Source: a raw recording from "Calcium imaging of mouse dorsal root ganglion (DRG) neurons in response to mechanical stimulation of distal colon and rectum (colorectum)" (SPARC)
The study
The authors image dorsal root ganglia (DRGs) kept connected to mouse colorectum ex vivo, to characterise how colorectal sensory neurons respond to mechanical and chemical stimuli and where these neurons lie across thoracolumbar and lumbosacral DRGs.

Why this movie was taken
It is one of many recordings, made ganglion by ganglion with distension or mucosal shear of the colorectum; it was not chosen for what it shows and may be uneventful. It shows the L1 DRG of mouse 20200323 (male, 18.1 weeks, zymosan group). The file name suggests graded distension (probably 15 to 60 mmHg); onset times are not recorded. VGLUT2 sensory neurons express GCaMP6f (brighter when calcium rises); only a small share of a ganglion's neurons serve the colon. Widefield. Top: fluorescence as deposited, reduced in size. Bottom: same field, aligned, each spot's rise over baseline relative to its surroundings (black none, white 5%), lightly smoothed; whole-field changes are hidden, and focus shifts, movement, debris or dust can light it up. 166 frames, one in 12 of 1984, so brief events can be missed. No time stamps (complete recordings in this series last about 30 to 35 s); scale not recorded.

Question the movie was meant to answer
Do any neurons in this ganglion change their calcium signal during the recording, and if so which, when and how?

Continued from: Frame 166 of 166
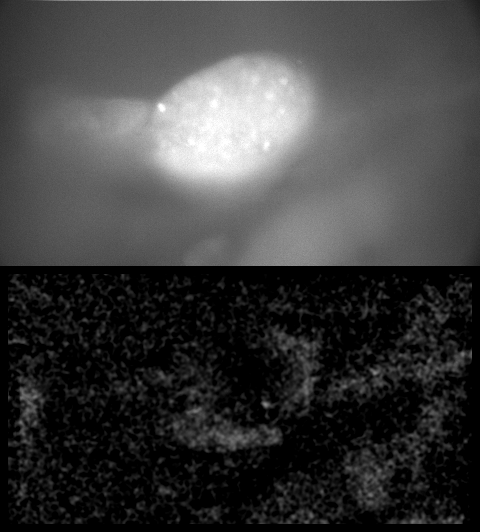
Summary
Colorectal afferents turn gut stretch into spikes. When these reach the soma in the ganglion, calcium channels open and GCaMP6f brightens, then fades as calcium is cleared. Times below assume about 0.2 s per frame (30 to 35 s in total). In this L1 ganglion a small set of VGLUT2 somata stayed bright throughout, without a clear transient. A few dimmer, compact spots changed slowly by about 2 to 3% over their surroundings, as sparse or sustained firing could produce. The ganglion was pulled toward its nerve four times and returned each time: at about frames 22 to 46, 54 to 78, 87 to 110 and 119 to 143. Each pull lasted nearly 5 s and each was larger than the last, reaching roughly 1, 3, 6 and 10% of the ganglion's length. This fits graded distension: the ganglion's other two distension recordings show the same growing series, two mucosal-flow recordings do not, and a similar preparation used 5 s steps of 15, 30, 45 and 60 mmHg [PMC6513768]. During the pulls, fixed specks in the optics made arcs and ovals, and from about frame 101 a shadow-like dimming crossed the far end and its surroundings.

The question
Yes, probably, for three small somata, but none responds clearly to distension. The central cell was raised at about frame 5, again around frames 41 to 45 and again near frame 73, with a low at frames 152 to 157. Its first decline came while the ganglion was still. Its neighbour, beside the bright soma near the lower far margin, was raised until about frame 34 and rose again from frame 151 to 160, staying up to the end. A point nearer the nerve rose slowly from about frame 20, stood out at frames 80 to 85 with the ganglion at rest, and was gone by frame 112. A spot near the lower margin, up at frames 8 to 34, is less secure because it appeared with a step in brightness. The central cell's second and third rises fell within the first two pulls, but its first came before any pull and the larger pulls brought nothing comparable. Specks and shading could hide small responses, so the rest of the ganglion is not shown to be silent.

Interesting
1. A few somata stay much brighter than the rest, including one where the nerve meets the ganglion. This could mean strong expression, high resting calcium or damage; the brightness is certain, its cause unknown. Calibrating each cell with ionomycin and calcium-free solution, plus a viability dye, would separate these.

2. The slow rises could be spontaneous firing, perhaps favoured by zymosan sensitisation. I am fairly confident that calcium changed, much less that zymosan matters. Another recording of this ganglion shows larger slow rises, up to about 7%, in other somata. In inflamed mice, lidocaine on the nerve silenced spontaneous calcium activity in ganglion neurons [PMC11017743]. Recording without a stimulus before and after such a block, in zymosan and control mice, with a calcium-independent red reporter for focus, would test it.

3. The pulls probably give the missing stimulus timing. Whether lumen pressure, gut contraction or the stimulator itself moves the nerve is a guess. Synchronised pressure and gut video, repeated with nifedipine to stop contractions and with the nerve slackened, would show which, and whether the pull itself excites neurons.

